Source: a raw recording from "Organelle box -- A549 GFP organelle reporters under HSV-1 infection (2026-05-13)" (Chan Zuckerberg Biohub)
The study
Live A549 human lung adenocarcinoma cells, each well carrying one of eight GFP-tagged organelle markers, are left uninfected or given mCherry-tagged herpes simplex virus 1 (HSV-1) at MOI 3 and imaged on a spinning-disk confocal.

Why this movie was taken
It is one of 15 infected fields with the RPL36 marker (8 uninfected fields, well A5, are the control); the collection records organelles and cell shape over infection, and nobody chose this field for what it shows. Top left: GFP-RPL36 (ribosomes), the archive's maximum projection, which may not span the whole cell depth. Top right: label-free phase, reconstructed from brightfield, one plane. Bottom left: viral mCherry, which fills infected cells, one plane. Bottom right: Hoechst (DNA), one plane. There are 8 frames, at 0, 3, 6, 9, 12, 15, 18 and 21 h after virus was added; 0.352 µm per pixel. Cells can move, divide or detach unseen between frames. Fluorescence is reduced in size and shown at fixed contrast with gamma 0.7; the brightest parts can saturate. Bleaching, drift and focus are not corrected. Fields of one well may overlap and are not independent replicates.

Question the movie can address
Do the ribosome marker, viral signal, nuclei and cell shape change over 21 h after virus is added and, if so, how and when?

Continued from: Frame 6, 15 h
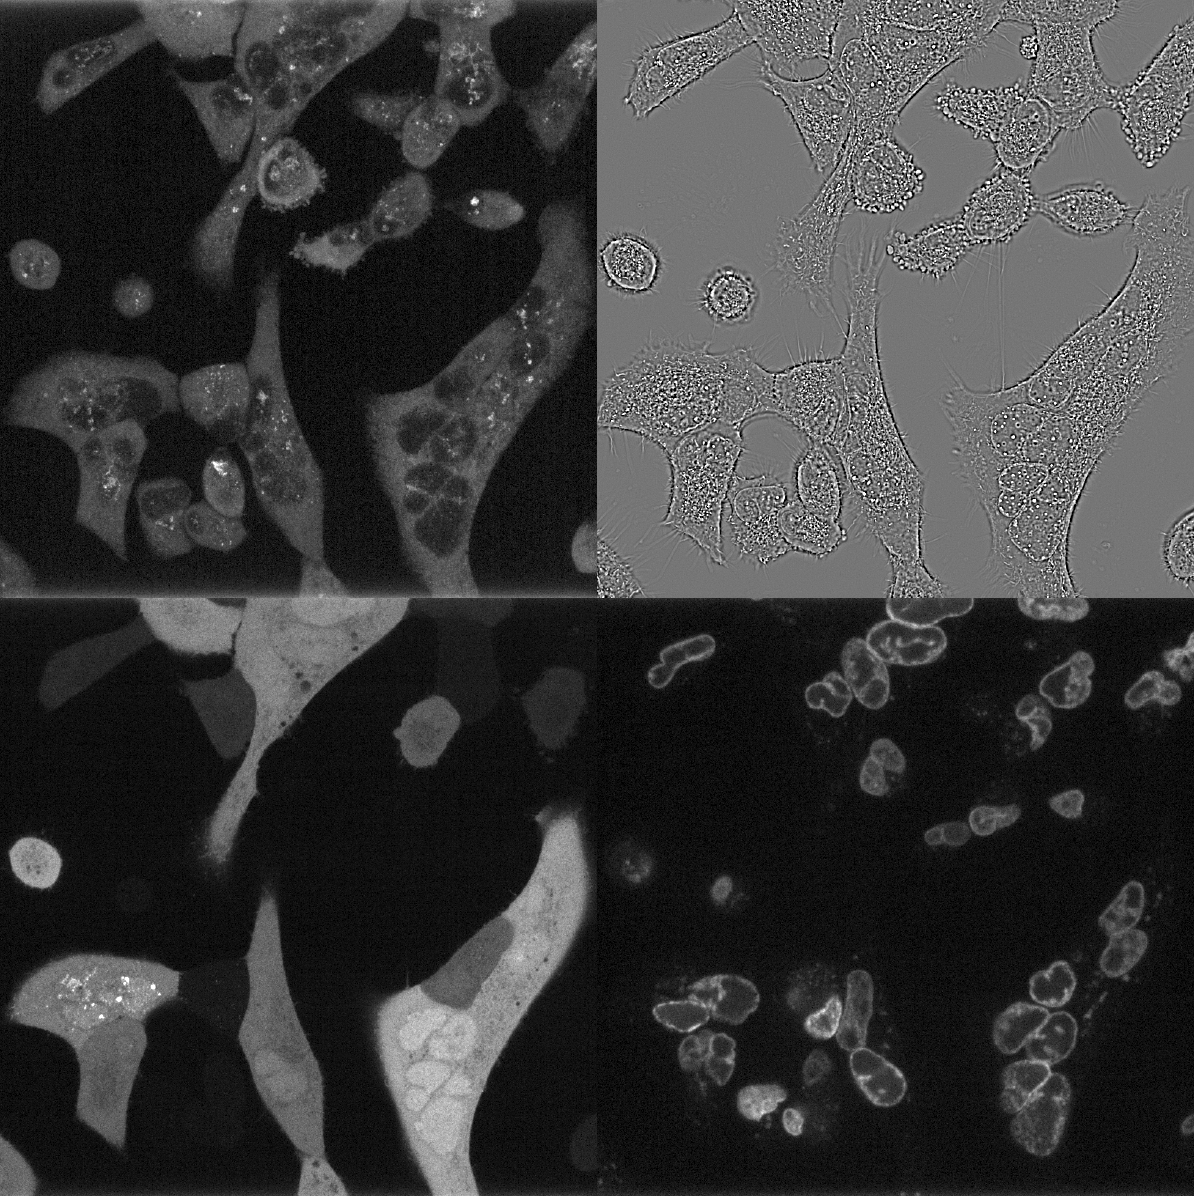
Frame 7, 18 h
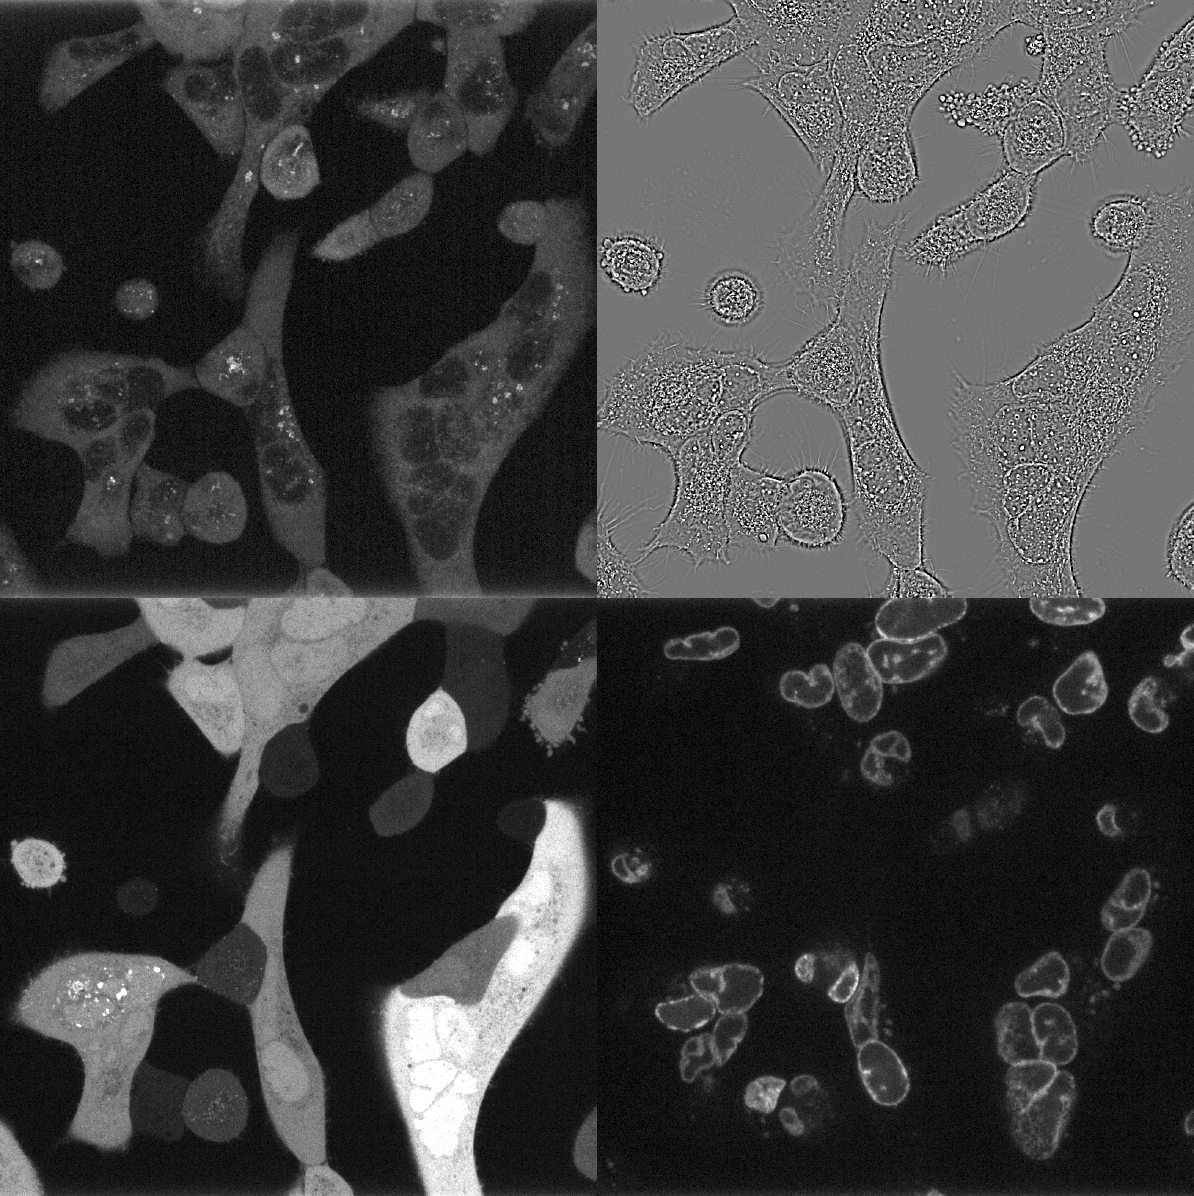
Infection is now reaching almost every remaining cell, both by new expression and by fusion. The former spindle cell and its lower neighbour had different mCherry levels at 15 h; they now share an almost even signal with no clear border, as expected if a fusion pore let their cytoplasm mix. The bright granules stay mostly in the former spindle's part, so they are not freely diffusing. Finer granules also appear in the cell linking this sheet to the upright central cell and in a rounded cell near the lower edge, both of which are only now gaining mCherry.

Other cells light up behind intact borders. The triangular cell beside the top sheet and a rounded upper-right cell gain mCherry steeply, and several formerly negative cells turn faintly positive. Contact alone therefore does not ensure fusion: the bordering territory still keeps its sharp edge while the large syncytium approaches display saturation.

Ribosome assembly sites are nearly gone in the syncytia, whose nuclei are mostly GFP-dark with rimmed chromatin. One blebbed cell under the top sheet has smoothed while gaining faint mCherry. Two others still bleb heavily: one beside the bright rounded cell has almost no mCherry, while one at the right edge is strongly positive, so blebbing still does not track expression.

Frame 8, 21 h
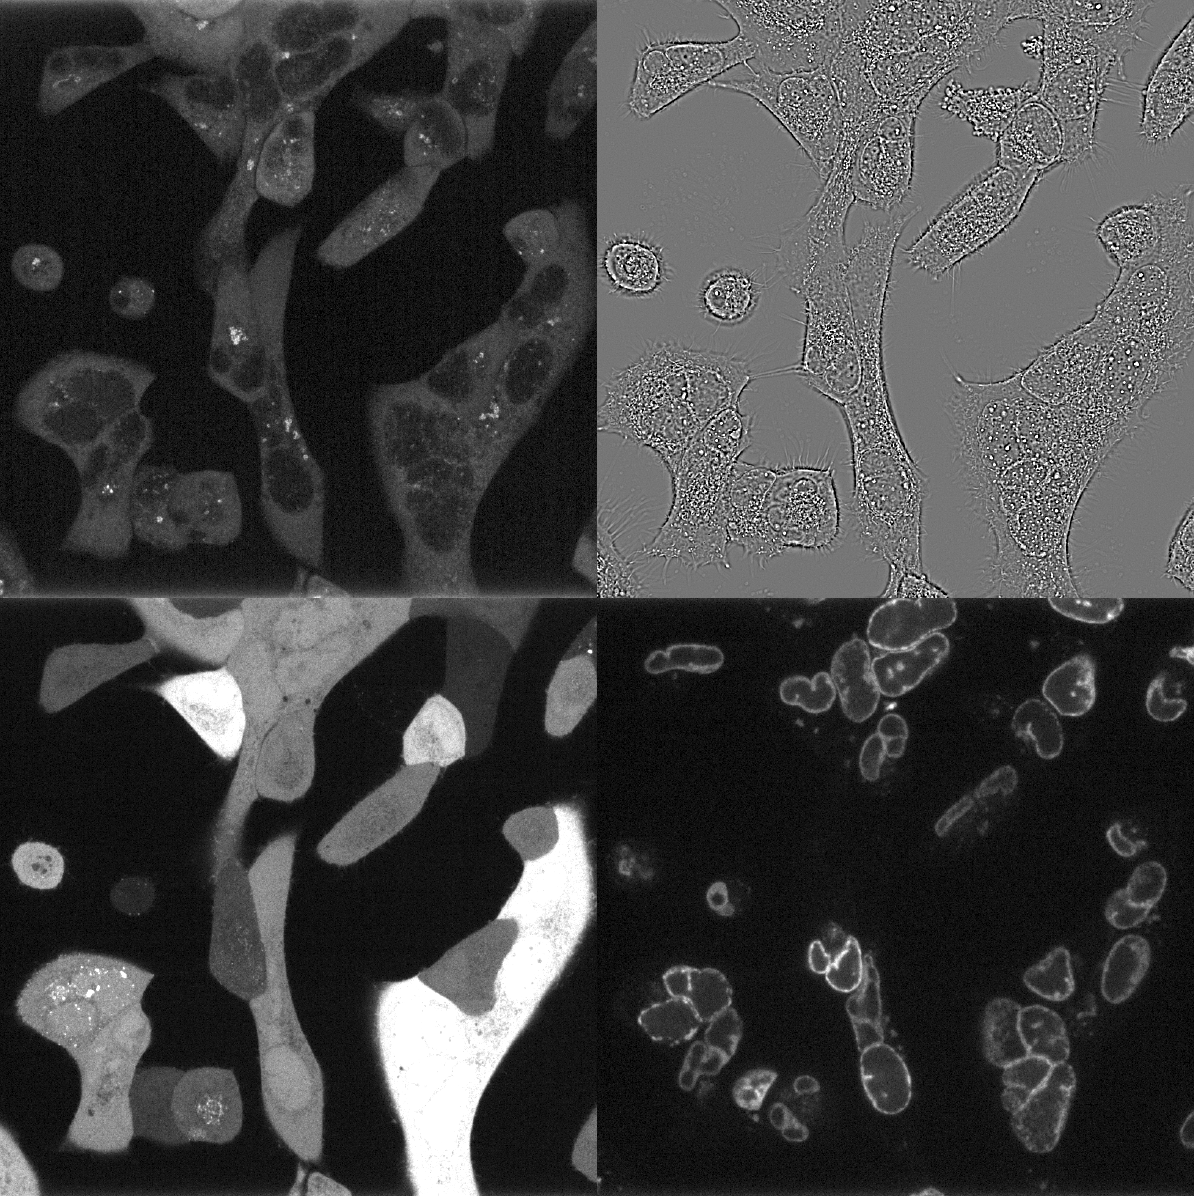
By 21 h the infection is catching up in late-starting cells and levelling off in some early ones. The triangular cell approaches display saturation, and the rounded cell under the top sheet and the small one on the large syncytium gain about seven- to eightfold in mCherry behind intact borders. The top sheet and upright central cell barely change, as does the territory bordering the large syncytium, perhaps because synthesis is slowing or turnover balances it. The large syncytium itself is too saturated to judge.

Fusion probably continues in the upper centre: a faintly positive cell and its negative neighbour are now one elongated body with even mCherry and two nuclei. The linking cell has pulled away from the former spindle's sheet, leaving only thin threads, and stretched toward the top sheet, so infected cells still move.

In the rounded cell under the top sheet, GFP-RPL36 strands fade as the rims that had begun to form in its nuclei at 18 h sharpen, repeating the earlier sequence. Cytoplasmic GFP persists across the field but at only about half its 0 h level, against roughly 90% in uninfected fields, so existing ribosomes probably outlast their assembly sites while the pool shrinks. Most cells stay attached and several have lost their blebs; widespread lysis is not seen.

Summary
HSV-1 replicates in the nucleus but depends on host ribosomes, whose subunits are assembled in nucleoli. At 0–6 h the A549 cells kept bright GFP-RPL36 nucleoli, and a compact pair, probably fresh daughters of a division, respread. By 6 h cells had retracted and one rounded cell showed weak mCherry. By 9 h a few cells clearly expressed virus, nucleoli were failing in the strongest of them, and the first had probably fused.

By 12 h syncytia, which HSV-1 glycoproteins can cause, were widespread, sharing cytoplasm and viral protein. Nucleoli became strands and fragments, and chromatin moved to the nuclear rim, consistent with unlabelled replication compartments filling the interior. From 15 to 21 h mCherry rose steeply in the large syncytium, late cells began expressing, more cells probably fused, and the top sheet levelled off.

Compact nucleoli were nearly gone by the end. Cytoplasmic GFP persisted at about half its starting level, so existing ribosomes probably outlast their assembly sites while the pool shrinks. Most infected cells stayed attached, without widespread lysis.

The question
Yes, all four change. Viral signal is weak in one cell at 6 h, clear in a few at 9 h and present in nearly all cell area by 18 h. In most expressing cells, compact GFP-RPL36 nucleoli fade or fragment from 9 to 15 h, while Hoechst changes from mostly filled nuclei (0–6 h) to rims, beginning in positive cells at 9 h and widespread by 15–21 h. Cell coverage falls from about 73% of the field (3 h) to 60% (6 h) and 49% (12 h) as cells retract and fuse.

Two uninfected fields (another well) instead fill in, to about 90% coverage, keep dividing, and keep compact nucleoli and mostly filled nuclei. Their cell GFP falls only 5–12%, against 47% here and 49% in a second infected field, so bleaching explains little of the loss. HSV-1 is known to shut off translation and deplete ribosomal subunits (PMC12204162), which would fit, but GFP intensity does not measure working ribosomes. The link between viral expression, rims and nucleolar loss is strong but correlative. Early retraction did not track mCherry cell by cell.

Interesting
1. Some central cells lost compact nucleoli by 15 h without detectable mCherry, and the body they probably formed was positive at 21 h. Nucleolar disruption may precede visible expression, or stress may cause it; confidence is moderate to low. The reverse order also occurs: a faintly positive body at 9 h still had compact nucleoli. Staining for ICP4 and nucleolin, or imaging every 20 minutes, would test this.

2. One cell kept a sharp border with the large syncytium from 12 to 21 h, although its own mCherry rose until 18 h. It may lack receptors, or its own infection may have reduced surface nectin-1. The border is certain, the cause a guess. Nectin-1 staining or mixed-colour fusion assays would help.

3. mCherry granules appeared in the former spindle cell by 9 h, coarsened, and stayed mostly in its part after apparent fusion; two other cells show similar specks from 18 h. They could be viral assembly sites, aggregates or lysosomes holding acid-resistant mCherry. Their restriction is fairly certain, their identity unknown. Capsid, Golgi and LAMP1 labelling, or electron microscopy, would distinguish these.

